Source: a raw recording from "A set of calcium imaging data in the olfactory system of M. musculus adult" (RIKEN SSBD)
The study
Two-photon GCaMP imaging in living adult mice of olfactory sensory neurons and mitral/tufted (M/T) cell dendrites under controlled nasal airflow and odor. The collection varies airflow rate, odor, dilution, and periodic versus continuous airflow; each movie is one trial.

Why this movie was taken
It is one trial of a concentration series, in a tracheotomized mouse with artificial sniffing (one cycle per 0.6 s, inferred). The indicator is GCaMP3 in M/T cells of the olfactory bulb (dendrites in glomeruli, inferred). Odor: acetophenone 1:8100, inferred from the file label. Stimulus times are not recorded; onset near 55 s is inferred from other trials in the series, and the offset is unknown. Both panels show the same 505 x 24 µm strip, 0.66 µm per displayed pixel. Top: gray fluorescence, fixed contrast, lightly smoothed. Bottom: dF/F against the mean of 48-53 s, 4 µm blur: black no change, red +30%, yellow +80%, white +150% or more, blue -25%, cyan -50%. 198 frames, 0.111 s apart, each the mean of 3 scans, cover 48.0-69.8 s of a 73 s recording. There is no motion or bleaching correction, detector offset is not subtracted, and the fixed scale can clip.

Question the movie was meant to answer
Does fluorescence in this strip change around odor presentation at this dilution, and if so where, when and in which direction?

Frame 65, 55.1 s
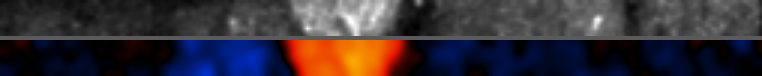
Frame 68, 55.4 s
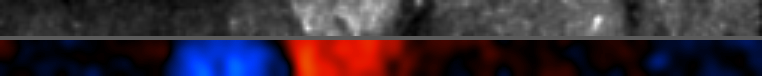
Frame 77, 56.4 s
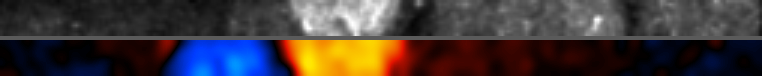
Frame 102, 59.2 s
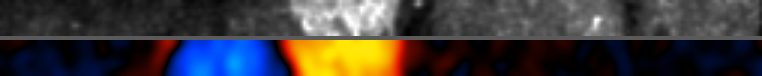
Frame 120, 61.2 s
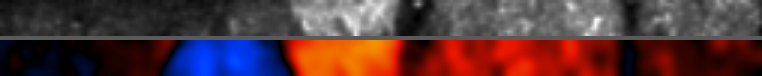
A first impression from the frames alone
Steady suppression abolishes the sniff rhythm while the partner pulses strongly. The neighbor falls to about 26% below baseline from the first odor sniff and holds there with under about 1% ripple, although its partner swings between about 40-50% and 85% on each sniff. Inhibition relayed from the partner sniff by sniff would be expected to leave some rhythm unless it is slow or saturating. Lost ongoing sensory input, such as odor antagonism of tonically or airflow-active receptors, fits as well as tonic interglomerular inhibition. After six seconds the neighbor returns to its normal swing without a clear rebound overall, which mildly favors lost drive. Low-calcium insensitivity of GCaMP3 could hide a small ripple.

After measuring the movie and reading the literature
One odor silences a glomerulus's airflow rhythm
In one trial, one glomerulus lost about nine tenths of its sniff-paced calcium signal while an odor was on and its neighbor pulsed strongly; the pulses nearly stopped, but the recording cannot tell lost nasal input from inhibition in the brain.

What cannot be settled comes first: this is one glomerulus in one acetophenone trial, and the tests that would name a cause (sensory-terminal or glutamate imaging, GABA blockade, a repeat) are not available.

Before odor, the glomerulus brightens and dims with every 0.6 s artificial sniff. During acetophenone its swing is smaller than any pre-odor or post-odor cycle in 8 of 8 windows, and in 10 of 10 column blocks its rhythm falls to 7-16%, while its partner swings more than twice as strongly as before. The image is stable at onset and adjacent glomeruli go in opposite directions. Averaging three scans dims such a rhythm by only about 6% in all epochs, so processing does not explain it; the 24 um strip does leave the rest of the glomerulus unseen.

Two corrections. About 11-12% of the rhythm remains, above noise and at the old phase, so it is reduced, not abolished. And lower brightness and lost rhythm are probably one event: the fall follows a 0.41 s decay like the partner's 0.44 s, and sniff-locked drive alone can account for the lost brightness. Five of six states across two movies lie on one line of rhythm against brightness; the sixth, guaiacol excitation, lies well below it.

This weakens the first reader's test. Near the floor, pulsed inhibition would also leave no ripple, and an inverted ripple worth 5% of the partner's would have escaped notice. Missing ripple does not argue against inhibition.

The other clues conflict. Recovery starts on the cycle of the partner's last full pulse and there is no overall rebound, which mildly favors lost drive. Against it, the partner deviates one frame (about 0.11 s) before the neighbor, as a relay would; a dim strip at far left loses its rhythm in 8 of 8 windows and a region at far right partly does, 4 of 8. Tissue at x440-590 keeps it. Those losses suggest either broader inhibition or several receptor channels.

In the one other movie, guaiacol excites this glomerulus and then leaves it dim with a small rhythm, so the loss during odor is not general to odors.

The nearest paper opened, PMC8059884, finds suppressed glutamate with nearly all suppressed M/T calcium. That precedent tips me to reduced drive, 50% against 40% for inhibition. What is left as new is a single clean example of an air-driven rhythm lost beside a pulsing neighbor. The probable source paper, Iwata et al. 2017, could not be read and may already plot it.

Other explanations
1. Inhibition inside the bulb, including slow or saturating: about 40%. For: the partner deviates one frame (about 0.11 s) before the neighbor, and rhythm is also lost or reduced in two other regions. Against: recovery on the cycle of the partner's last full pulse, no overall rebound. At the floor, pulsed inhibition would leave no ripple, so missing ripple is not evidence against it. The one-frame lead is also what separate sensory latencies would give.
2. Partner scatter cancelled by antiphase inhibition: under 5%. Added antiphase ripple of 5% of the partner's changes the result little (1.05 to 1.18), 10% is evident (2.11).
3. Motion, focus or clipping: under 3%. Shift <=0.15 px to frame 100; adjacent glomeruli move in opposite directions; no zero pixels in the neighbor, 0.9% clipped in the partner.
4. Loss of airflow: under 2%; partner and x440-590 keep the rhythm.
5. Display processing: each frame averages 3 scans, which cuts a 0.6 s rhythm by only about 6% (inference, sinc), equally in all epochs; the 4 um blur affects only the dF/F panel, and the loss is in the gray panel; the 24 um excerpt shows only part of the glomerulus. None could produce the loss, but it says nothing about the rest of the glomerulus.
6. GCaMP3 insensitivity: likely hides some residual activity.

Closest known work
Nearest opened: PMC8059884. Same: odor-suppressed M/T calcium in glomeruli, nearly always with suppressed glutamate (exceptions 2 of 72 anesthetized, 5 of 92 awake), ascribed to OSN adaptation, receptor inhibition or less external tufted drive. Differs: loss of an air-driven sniff rhythm beside a pulsing partner was not in the passages read. Left as new: one example of that loss, with mean and rhythm falling together.
PMC6597857 (opened): suppression under artificial inhalation; its detection depends on baseline activity, the floor limit here.
PMC13116878 (opened): airflow contributes to basal glomerular activity; odors can give graded decreases; cites Iwata 2017 for airflow responses.
PMC7335155 (opened): antagonism in OSN terminals and cell bodies, for odor mixtures and not airflow.
PMC3610170 (opened): M/T imaging and sniff modulation; no matching passage found.
Inagaki et al. 2020 known only from citations. PMC6367436 and PMC11908152: abstract openings only.

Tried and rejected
Motion: shifts <=0.15 px to frame 100, later up to 0.7 px. Clipping, repeated frames: none that matter. Residual as partner light alone: phase differs by 63 deg, correlation 0.29. Far-left rhythm as neighbor scatter: phase differs by about 35 deg, and after guaiacol it stays while the neighbor's falls. Separate tonic component: not required, though a lower true floor would allow one. Rebound: none overall. My earlier statement of a 0.2-0.3 s partner lead compared a rise with a peak and is withdrawn; the template test gives one frame.

